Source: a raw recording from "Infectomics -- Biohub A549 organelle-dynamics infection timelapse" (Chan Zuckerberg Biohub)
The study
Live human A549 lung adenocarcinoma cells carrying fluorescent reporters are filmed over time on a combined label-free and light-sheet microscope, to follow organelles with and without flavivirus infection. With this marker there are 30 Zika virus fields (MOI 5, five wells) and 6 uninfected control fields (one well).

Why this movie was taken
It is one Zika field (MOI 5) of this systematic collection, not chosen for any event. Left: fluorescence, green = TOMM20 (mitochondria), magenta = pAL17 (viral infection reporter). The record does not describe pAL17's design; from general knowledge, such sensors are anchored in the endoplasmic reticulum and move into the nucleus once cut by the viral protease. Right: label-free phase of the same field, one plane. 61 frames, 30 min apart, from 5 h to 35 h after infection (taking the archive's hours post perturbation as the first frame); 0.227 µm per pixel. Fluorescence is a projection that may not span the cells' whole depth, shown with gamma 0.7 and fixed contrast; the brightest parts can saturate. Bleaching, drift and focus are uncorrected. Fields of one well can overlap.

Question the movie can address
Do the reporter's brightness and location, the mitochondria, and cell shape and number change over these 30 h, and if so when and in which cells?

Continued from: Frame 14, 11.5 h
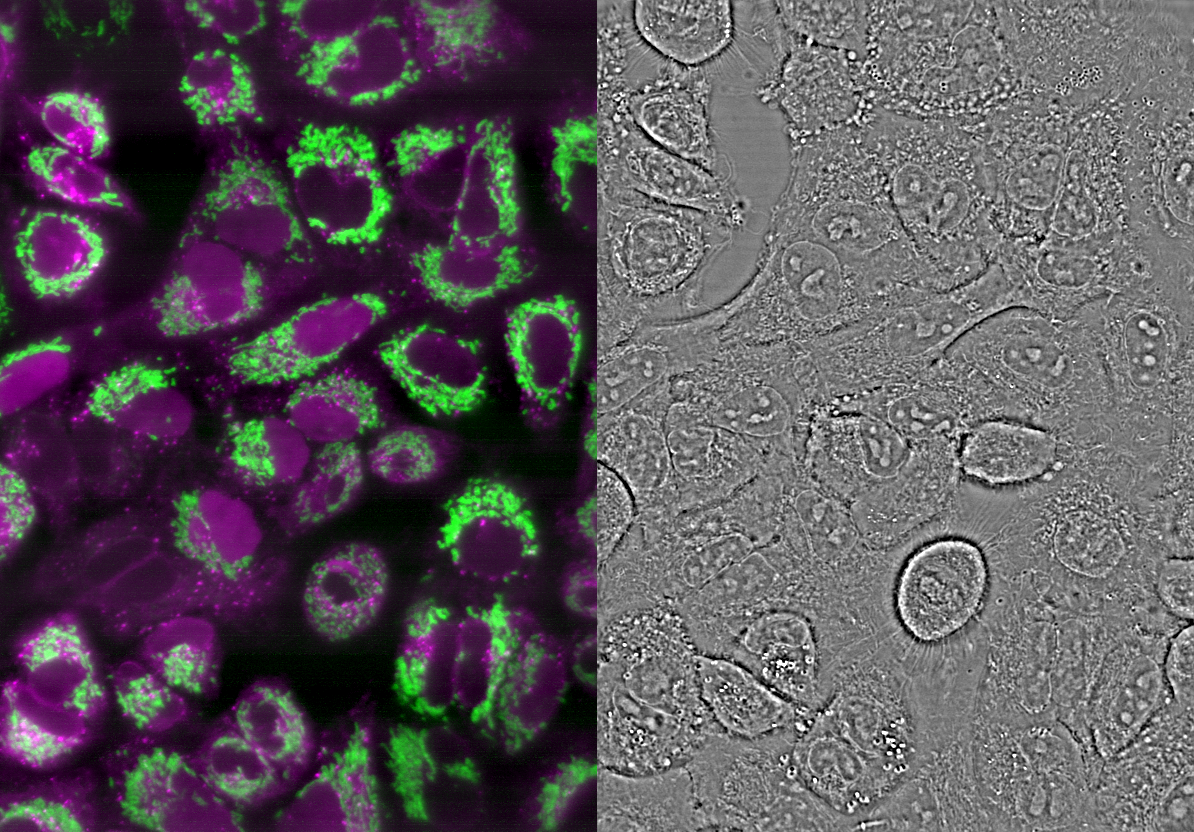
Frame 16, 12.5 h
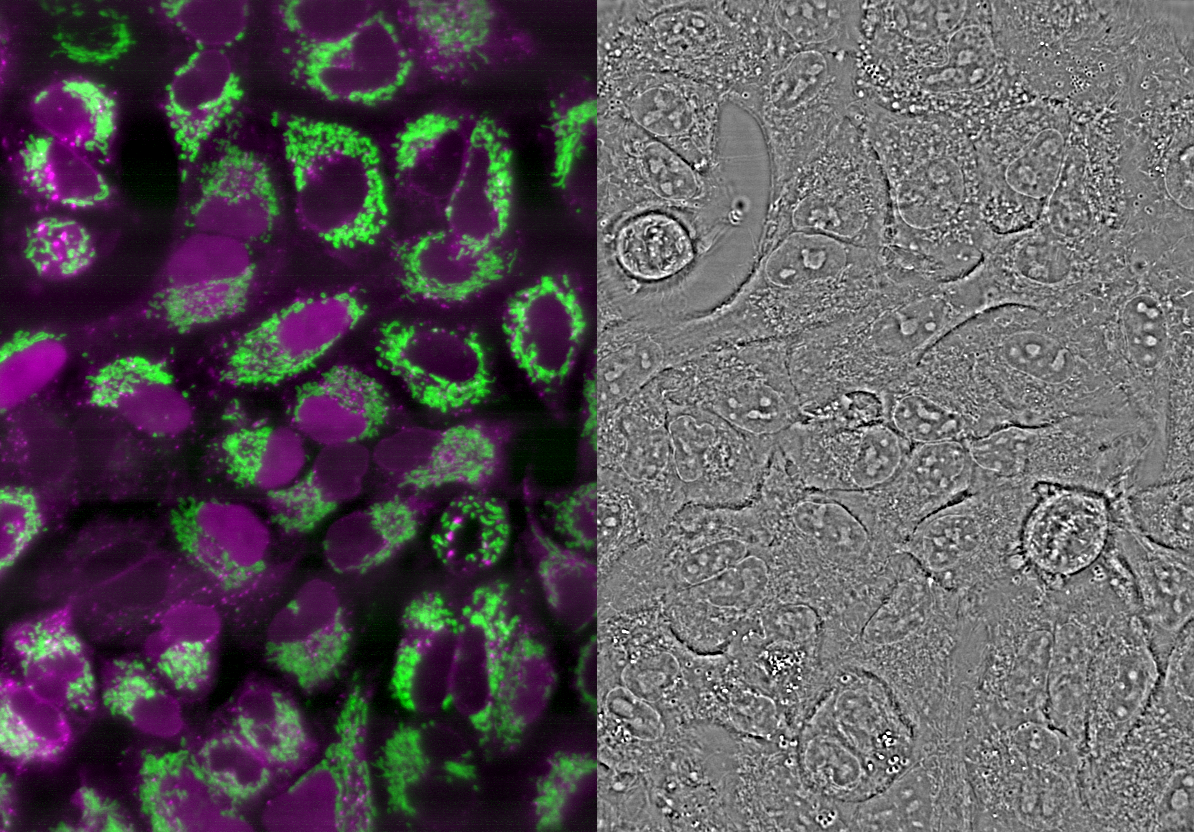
The sheet keeps cycling, with one mitosis finishing and two more cells entering, while reporter moves into the nuclei of a few non-dividing cells. The cell that was round on retraction fibres is two daughters by 12.0 h; by 12.5 h both have flattened, refilled their nuclei with pAL17 and moved their mitochondria to one side. The slightly older central sisters and the lower droplet-bearing daughter do the same, supporting import into rebuilt nuclei.

The lower patch-bearing cell beside the gap and the cell with the thick mitochondrial arc both round up. Each shows a bright juxtanuclear pAL17 cluster at 12.0 h that becomes scattered clumps by 12.5 h, probably as those membranes disperse in mitosis. In the second cell the dense arc breaks into short rods around a dark centre. In other cells, CDK1 activates the fission protein Drp1 at mitosis, so this fragmentation need not mean infection.

The TOMM20-dim upper-left cell has re-spread, but any sister is not clearly visible. The left-edge nucleus now holds nearly three times its 9.5 h signal and stands out from the sheet. The slanted central nucleus has risen more modestly, while the reporter around its mitochondria thins. Loss from the cytoplasm with gain in the nucleus is the pattern cleavage predicts.

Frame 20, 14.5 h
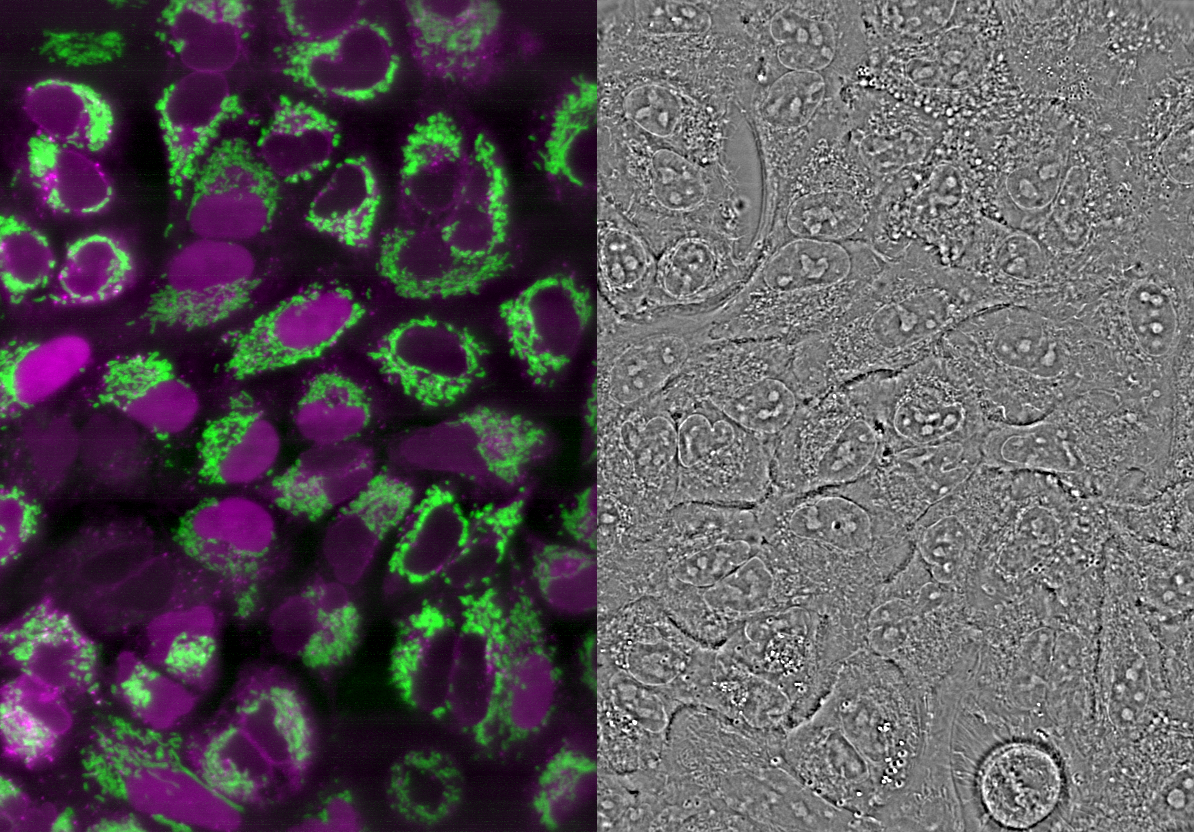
Division continues, but several spread cells are now shifting their reporter from cytoplasm to nucleus. The cell beside the gap splits by 13.0 h; by 13.5 h its daughters have smooth nuclear pAL17 again, and their spreading helps narrow the gap. The thick-arc cell shows two separated chromosome masses in phase at 13.0 h, so it is in anaphase. Its fragmented mitochondria rebuild a thick ring in the larger daughter by 14.5 h, which supports reversible mitotic fission over viral damage. A third cell, with a broad mitochondrial ring, rounds by 13.5 h and divides by 14.0 h; both daughters are spread by 14.5 h, with weak nuclear pAL17. Near the lower edge another cell has rounded, with a chromosome-like band across its centre, probably metaphase.

The left-edge nucleus brightens by another third without dividing, and its area stays about constant, so compaction is not the cause. The slanted nucleus and several other central nuclei end well above their own cytoplasm, mainly because the reporter around their mitochondria fades. About seven of thirty measured nuclei now exceed 1.5 times their cytoplasm, against none in uninfected fields at this time. Viral cleavage is the best explanation, although no infection marker reports it directly; mitochondria in these cells remain tubular.

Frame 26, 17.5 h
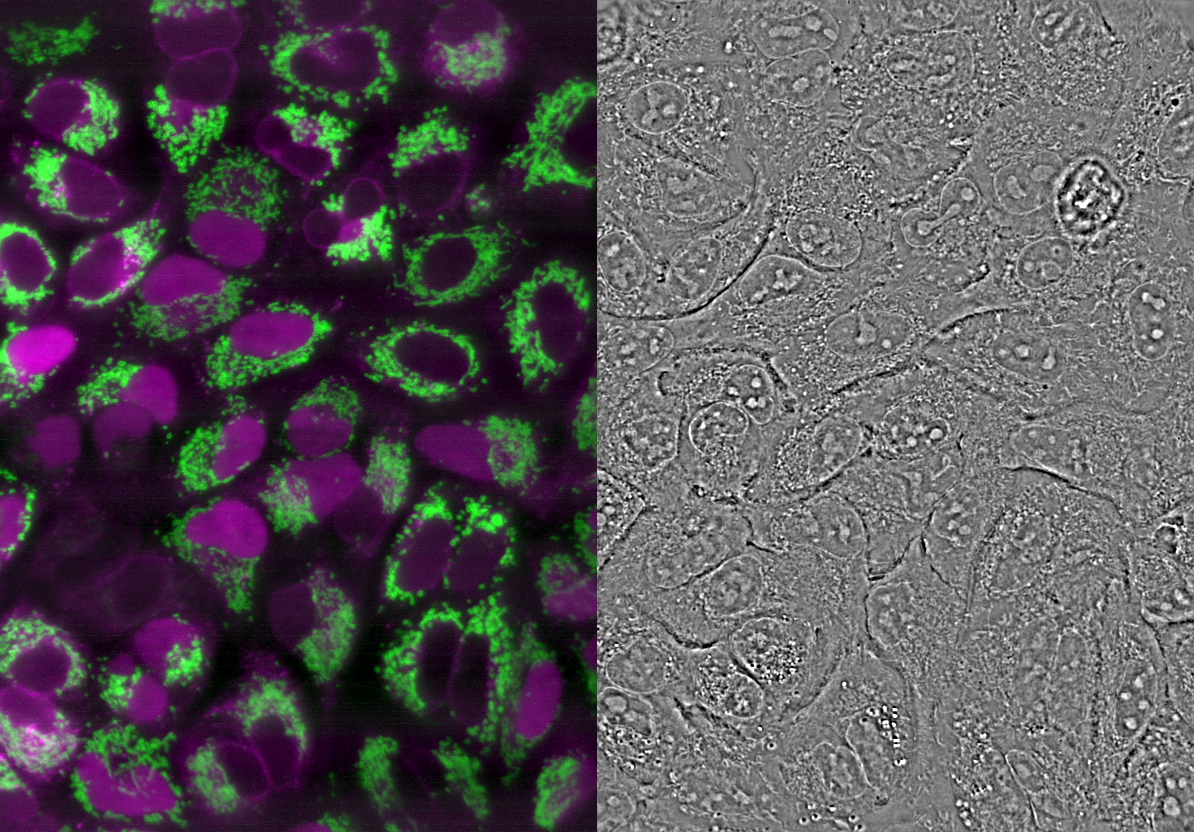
Reporter-filled nuclei become common in this interval, and the first clear death occurs. By 16.5 h about eleven of twenty-eight measured nuclei hold more than 1.5 times the pAL17 of their cytoplasm; uninfected nuclei hold about 0.7. The left-edge nucleus levels off near four times its 9.5 h signal. Even the TOMM20-poor daughters born at 8.5 h fill their nuclei, and one of these curves around a granular zone beside it. In other Zika-infected cells the nucleus typically bends into a bean shape against the viral replication compartment (PMC8699624), so this is probably viral.

A different deformation appears in the reporter-dim daughters of the 14.0 h division. In one, mitochondria shift to one side by 16.0 h and the nucleus narrows into two joined lobes by 17.0 h, with a pAL17 cluster in the notch; its sister's nucleus is also folding. Two sisters changing within hours of their mitosis point to faulty nuclear reassembly or pulling from the centrosome region rather than infection.

Near the upper right, one cell becomes a cluster of refractile blebs by 15.5 h, then fades to a compact body by 17.5 h, probably through apoptosis; one death does not show a viral cause. The metaphase cell had split by 15.0 h.

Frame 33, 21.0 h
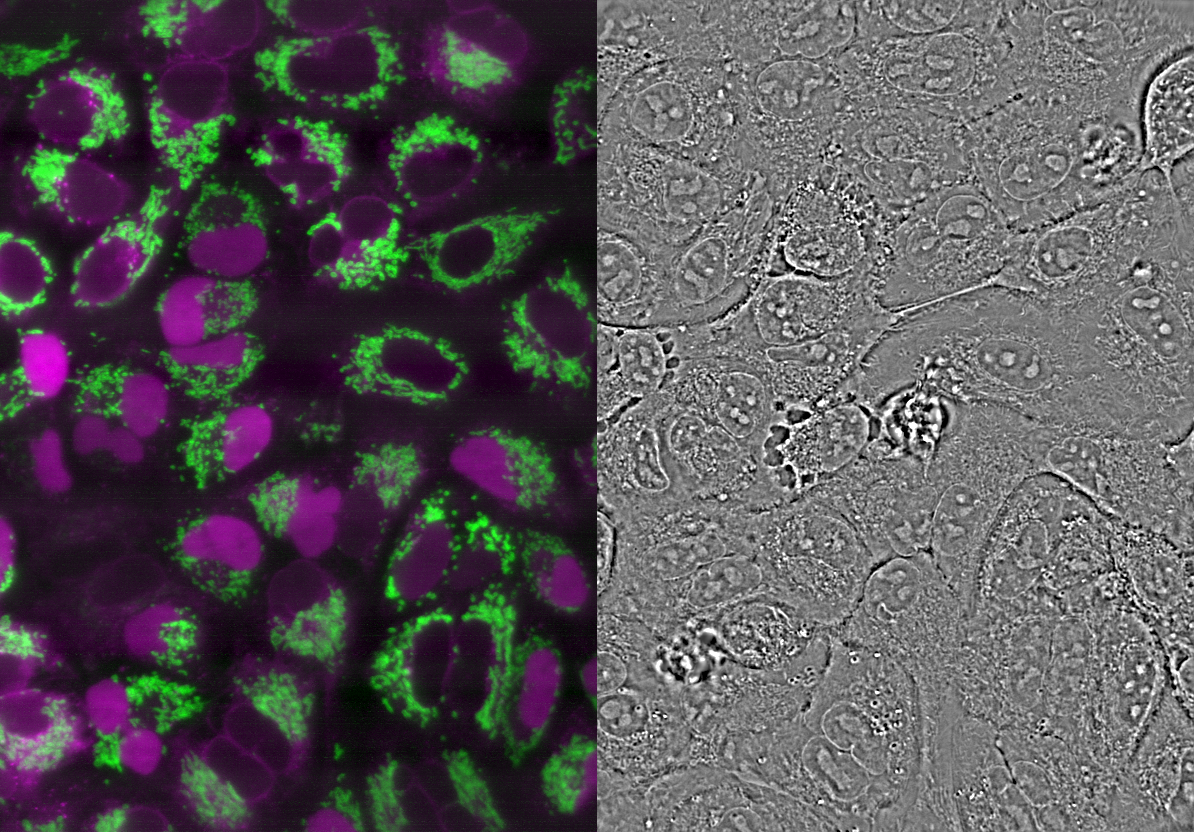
Cell loss and nuclear deformation now overtake division, and both fall largely on cells whose reporter has moved into the nucleus. A droplet-bearing daughter at the lower left collapses into refractile blebs at 19.5 h, and a central cell that was still spread then follows by 20.0 h. Both had reporter-filled nuclei beforehand; in the central cell this came from loss of cytoplasmic reporter, not from a brighter nucleus. Its mitochondria fragment and fade, probably through apoptosis and membrane leakage.

The most striking nucleus lies near the lower-left edge. Filled with reporter, it becomes C-shaped by 18.5 h and two separate-looking masses by 20.0 h around a hollow lined by mitochondria, with no rounding or mitosis. Other filled nuclei become notched or crescent-shaped, as expected where a replication compartment presses inward. The dumbbell nucleus and its multilobed sister above are different: both are reporter-dim and were born at 14.0 h, so abnormal reassembly is more likely there.

The left-edge nucleus loses about a fifth of its area by 21.0 h without brightening in proportion, as vacuoles or blebs rim its cell. Similar smooth pockets open around a compact central cell from 20.5 h. At the upper-right edge a cell has rounded, its fate open.

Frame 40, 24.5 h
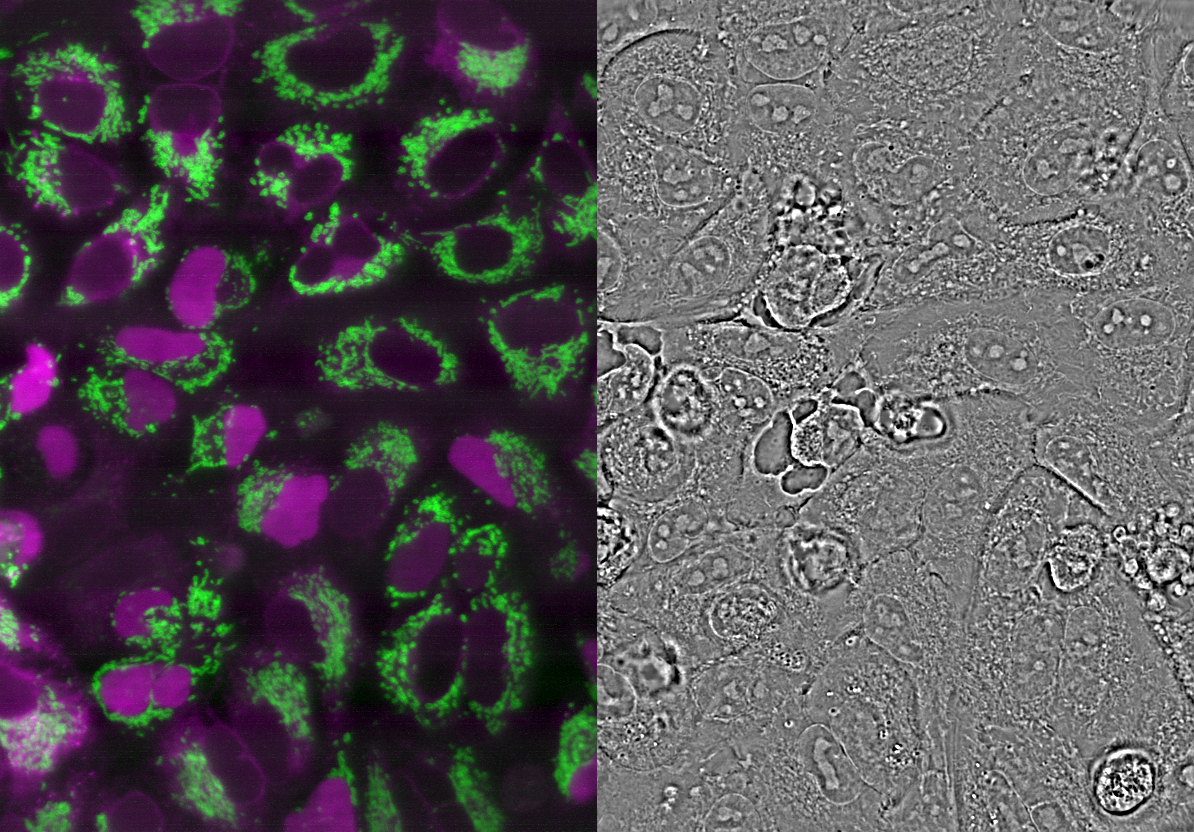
Cell death now spreads through the sheet, probably by apoptosis. At least five cells collapse into refractile blebs: the one with a multilobed nucleus near the left edge and a lower-right cell by 22.0 h, a lower-central cell by 22.5 h, the granular upper central cell by 24.0 h and a right-edge cell by 24.5 h. Each loses its nuclear pAL17 and mitochondria within about an hour, suggesting late, rapid membrane failure.

These cells had moved their reporter into the nucleus hours before, the lower-central one to about four times its cytoplasm, whereas cells with dim nuclei ringed by mitochondria mostly survive. Uninfected fields show neither such nuclei nor this wave of blebbing. Infection, read by the reporter, therefore probably precedes death, though the movie does not test the cause. The granular cell's nucleus curved around a mitochondria-rimmed zone for hours before collapse, and its neighbour now looks similar, perhaps from a replication compartment.

The bright left-edge cell and a central one enlarge smooth vacuoles or blebs yet keep nuclear reporter, so this damage can outlast rapid blebbing. The rounded upper-right cell was smaller and still round at 21.5 h and had spread by 22.0 h; it probably divided, with a sister beyond the field. I see no other division.

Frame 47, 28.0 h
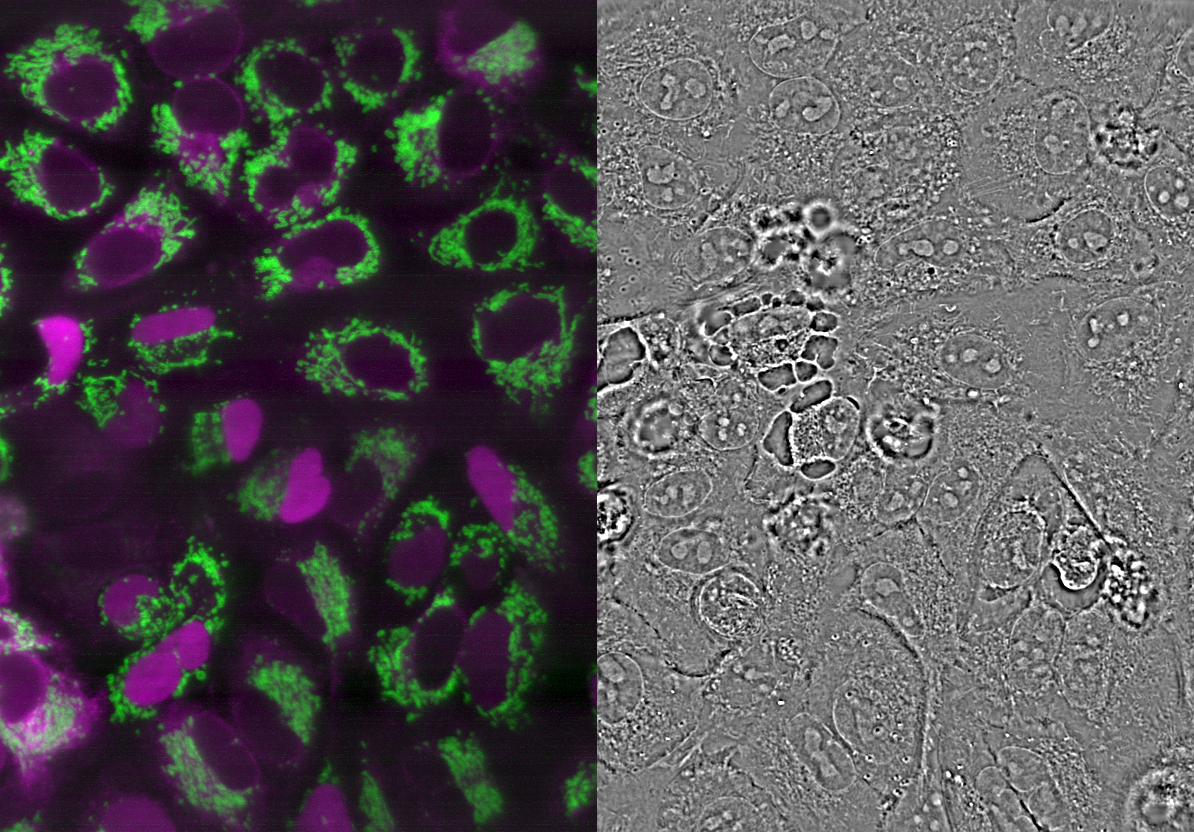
The cells now diverge more clearly, with reporter-filled cells dying or vacuolating while a reporter-dim cell divides. The upper central cell with a broad mitochondrial ring rounds on retraction fibres at 25.0 h and becomes two daughters by 25.5 h, each rebuilding a ring around a dim nucleus. It may be uninfected or at an earlier stage.

The neighbour whose nucleus cupped a mitochondria-rimmed zone collapses by 25.0 h, as its nuclear pAL17 and mitochondria shrink into small fragments that then fade. A left-side reporter-filled cell loses its nuclear signal by 25.5 h amid blebbing. The abrupt loss again suggests apoptosis with membrane failure.

A slower injury develops in the central cell with the flattened nucleus, the former slanted cell, which gains a rim of smooth pockets from 26.0 h yet keeps its mitochondria and nuclear reporter at 28.0 h. In the compact cell beside it the pockets have begun to shrink. Zika causes ER-derived vacuolation and paraptosis-like death in other cells (PMC6971992), but these pockets lie at the cell margin, outside the granular cytoplasm, so surface blebs or fluid trapped between cells fit better. Both cells have held their reporter mainly in the nucleus for hours, as uninfected cells do not, so infection is likely though not stained for.

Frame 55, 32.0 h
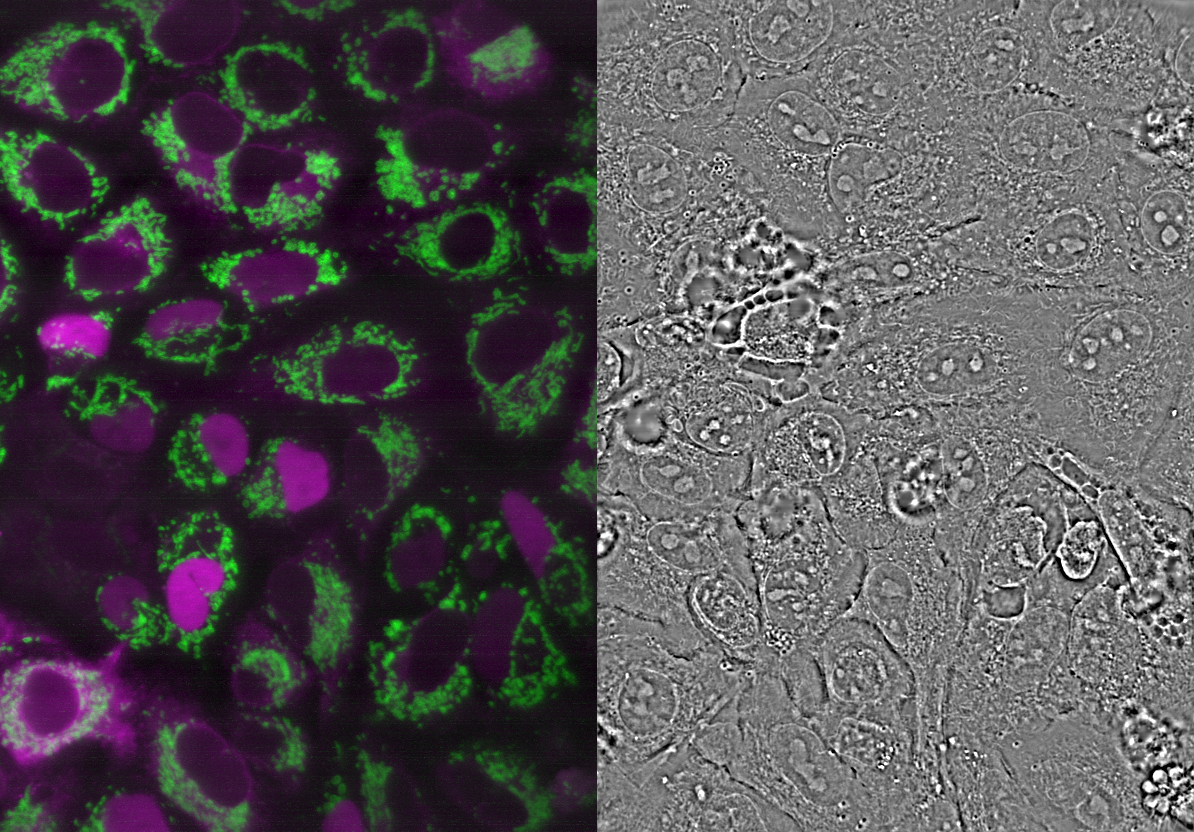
The vacuole-like injury proves partly reversible, while a new cell begins to show protease-like reporter movement. The compact central cell loses most of its peripheral pockets by about 29.5 h and lies flat at 32.0 h with a clear nuclear rim, separate mitochondria and nuclear pAL17 intact. Retractable blebs or fluid pockets fit this better than fixed ER vacuoles. The pockets around its flattened-nucleus neighbour instead enlarge into a full ring at about 30.5 h before starting to shrink, and its nuclear signal falls by about a third.

A central nucleus, the once bilobed daughter of the 14.0 h division, has stayed dim beside its pAL17 patch. From 29.5 h it rounds out and fills evenly, nearly doubling by 32.0 h while the surrounding reporter fades. No mitosis intervenes, so this looks like late viral cleavage, perhaps in a cell infected in a second round.

Division continues: a reporter-dim lower-central cell is spread at 30.5 h and two daughters by 31.5 h. A rounded lower-right edge cell breaks into refractile blebs by 30.5 h, probably apoptosis. The long lower-left nucleus shortens and brightens by 31.5 h with little change in total signal, so compaction explains it. The cell beneath the bright left-edge cell loses about half its nuclear reporter.

